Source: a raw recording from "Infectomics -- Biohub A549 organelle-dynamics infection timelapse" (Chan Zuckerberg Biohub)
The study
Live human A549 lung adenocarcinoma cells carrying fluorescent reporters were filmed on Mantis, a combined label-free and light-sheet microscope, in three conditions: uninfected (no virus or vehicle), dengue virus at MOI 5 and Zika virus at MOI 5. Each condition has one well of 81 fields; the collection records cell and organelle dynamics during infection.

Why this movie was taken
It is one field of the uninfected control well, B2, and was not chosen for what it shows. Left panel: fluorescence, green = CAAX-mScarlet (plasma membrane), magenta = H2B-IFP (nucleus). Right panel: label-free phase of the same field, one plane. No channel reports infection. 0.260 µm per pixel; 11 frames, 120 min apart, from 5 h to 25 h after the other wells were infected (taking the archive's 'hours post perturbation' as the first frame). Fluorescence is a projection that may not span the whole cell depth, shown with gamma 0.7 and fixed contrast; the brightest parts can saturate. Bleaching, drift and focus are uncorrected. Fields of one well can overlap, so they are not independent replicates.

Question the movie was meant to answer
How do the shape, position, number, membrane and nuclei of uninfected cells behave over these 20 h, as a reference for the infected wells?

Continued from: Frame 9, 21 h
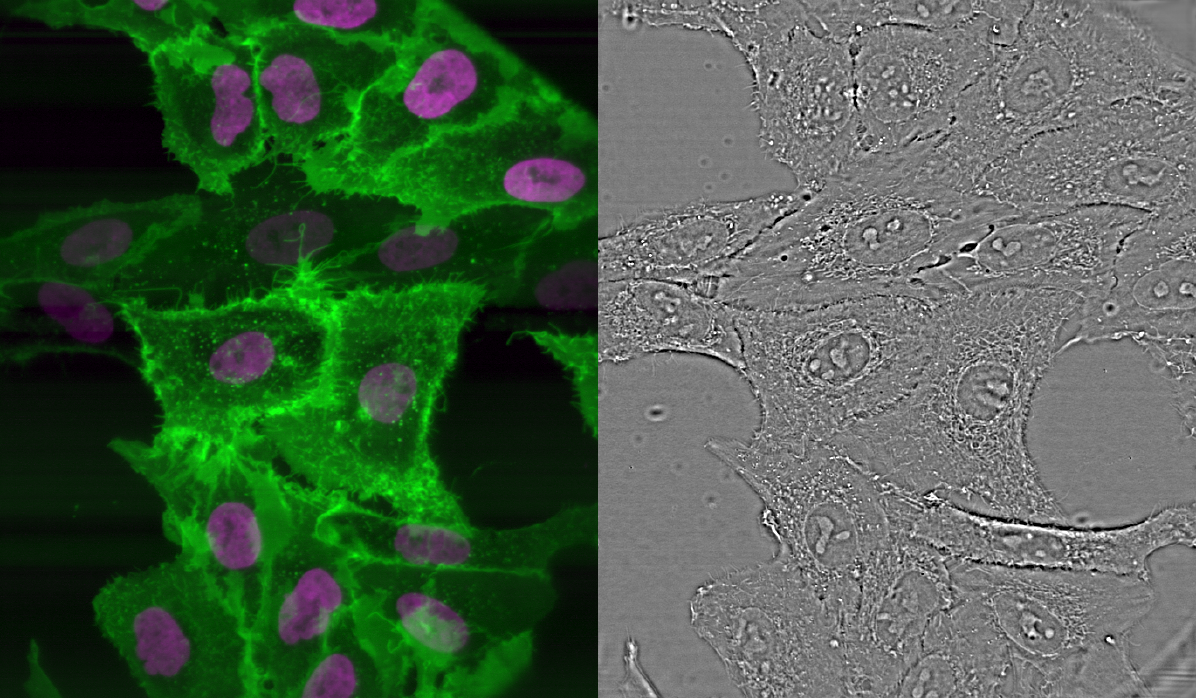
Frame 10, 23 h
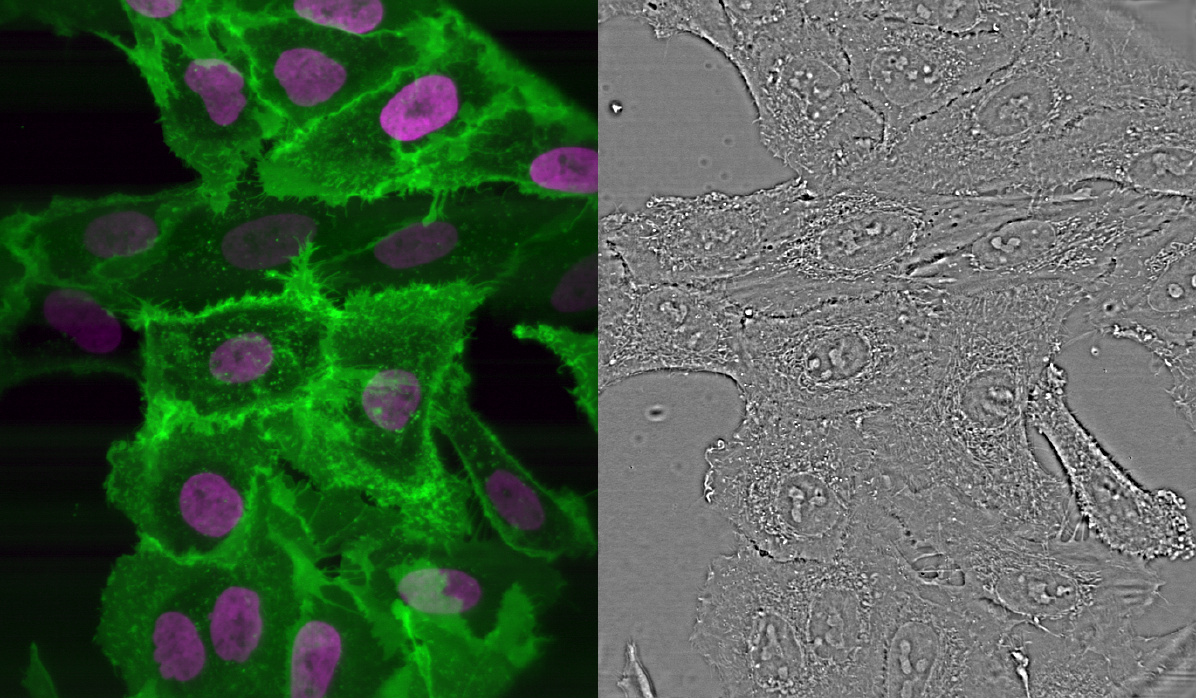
The probable daughters at the top settle into interphase and separate while staying in the sheet. Their nuclei move from about 17 to 24 µm apart and lose some of the bend and notch, consistent with nuclear growth and rounding after mitosis. The neighbour to their right pushes a lamella toward their border.

The lower group rearranges again, still with six nuclei. The refractile spindle cell has probably swung round and moved outward: its narrow end lies along the strongly labelled pair's flank, while its broad end ruffles on free substrate. Thin strands remain near its former place, probably retraction fibres. The leading newcomer broadens against the pair. Two lower nuclei now lie close with no clear border between them. They were in separate cells at 21 h: a CAAX-rich border stood between them, and the nucleus that moved in still carries the same tiny H2B bud. They are therefore not fresh products of one division. One cell sliding under or over the other, or a border too faint to see, is likelier than fusion.

Over the dim cells, an upper lamella retracts to a few stalks, and the gaps between those cells close. The strongly labelled pair's filopodial tuft gathers into a spike, while a membrane sheet extends from the seam over one nucleus. No mitosis or death is visible.

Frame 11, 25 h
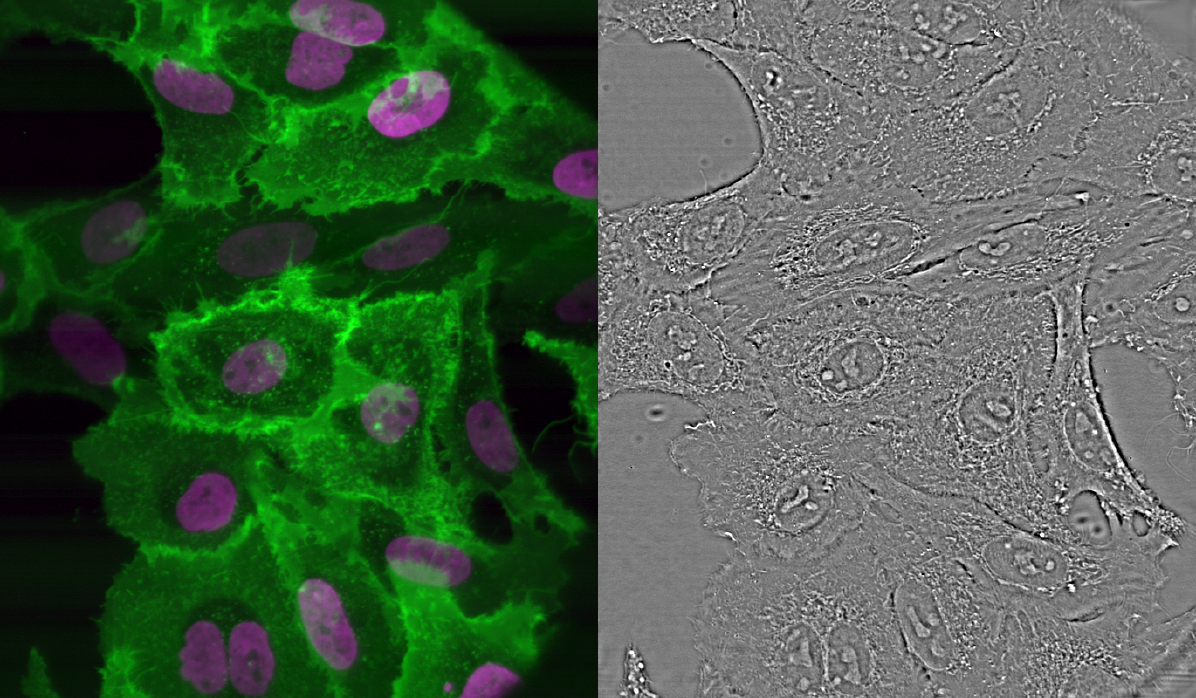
The sheet knits together further at the close, mainly by spreading. The spindle cell, previously compact and refractile, flattens along the strongly labelled pair's flank, its nucleus moving with it. It now reaches the dim cells at one end and joins lower neighbours at the other, enclosing small bare patches. New adhesions probably carry this spreading. The leading newcomer fans a lamella into free space as the pair's left cell withdraws its angular corner and rounds up its outline.

The two close lower nuclei have moved together and now touch. CAAX still shows no border between them, and in phase the granular organelles form one cap over both, as in a shared cytoplasm. Because the nuclei came from separate cells, failed cytokinesis cannot explain their pairing; cell fusion or close overlap remains, and the movie cannot tell which. Another nucleus enters below with a small H2B body beside it, possibly a second micronucleus. One probable daughter's nucleus now overlaps a neighbour's in projection.

Over 20 h, uninfected cells therefore show repeated ruffling, reversible nuclear pinching and lobing, crowding and probable divisions, with no visible death, so none of these features alone would indicate infection.

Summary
Uninfected A549 cells crawl by building actin-driven lamellae and ruffles at some edges while, probably, myosin pulls others in; contacts between cells let neighbours slide without breaking the group. CAAX-mScarlet and phase show these edges reshaping at every interval, and H2B-IFP shows nuclei shifting and deforming with them.

At 5 h a central island and smaller groups lay on largely bare substrate. From 7 to 13 h the cells moved ruffles from flank to flank, and gaps opened and closed, while two H2B bodies at the island's pointed end came together as one notched nucleus. At 15 h the lower pair separated, and one partner's place was taken by a small cell with a lobed nucleus. By 17 h six nuclei filled that space, at least two from outside the view and some probably from division: one large nucleus gave way to two lobed ones with equal H2B. Newcomers joined the island at 19 h. Between 19 and 21 h the upper cell probably divided, leaving two smaller nuclei beside a new membrane border. By 25 h the cells formed a flatter, nearly continuous sheet with a few bare patches. No death was visible.

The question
Partly answered. Cells changed from compact or pointed shapes to broader, mutually bordered ones, although the dim cells elongated (5, 15, 25 h). Position varied greatly: the strongly labelled nuclei shifted less than 10 µm overall, while the spindle cell's nucleus probably moved about 45 µm in its last 6 h. Nuclei in view, including cut ones, rose from 12 to about 20 through immigration and probable divisions (13 to 15, 15 to 17 and 19 to 21 h), whose shares cannot be fixed. Membranes ruffled throughout and borders increased. Nuclei stayed in interphase in every frame, with reversible notching and pinching. H2B-IFP dimmed across nearly all nuclei between 5 and 7 h, and shadow bands cross the field, so brightness alone is a poor guide to nuclear state. Two-hour gaps hide mitosis, and one unreplicated field cannot give rates or show what differs with infection.

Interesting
1. Membrane sheets lie over neighbours' nuclei, whose CAAX overlay ends at sharp edges (5, 11, 25 h). Contact inhibition of locomotion may be weak. Overlap is likely, though the projection hides which cell is on top. Confocal stacks with mosaic membrane labels and E-cadherin staining would test it.

2. The upper cell carried a small H2B body, probably a micronucleus, that stayed distinct for 14 h and was no longer seen after the probable division (5 to 21 h). It could have rejoined a daughter nucleus, or be hidden; in HeLa cells treated with etoposide only a minority of micronuclei rejoin at mitosis and most persist (PMC7502055). My confidence is moderate for a micronucleus and low for its fate. The two nuclei also hold about 1.5 times the earlier H2B signal, which a clean division would not give. Imaging every few minutes in three dimensions, with lamin and centromere markers, would follow both.

3. Two lower nuclei touch at 25 h without a visible membrane between them, under one cap of granules. At 21 h they sat in separate cells with a border between them, so failed cytokinesis is unlikely; cell fusion or overlapping cells remain, and I am unsure which. Optical sections through a membrane stain would show whether they share a cytoplasm. Such apparent binucleation without virus matters if infected wells are scored for fusion.

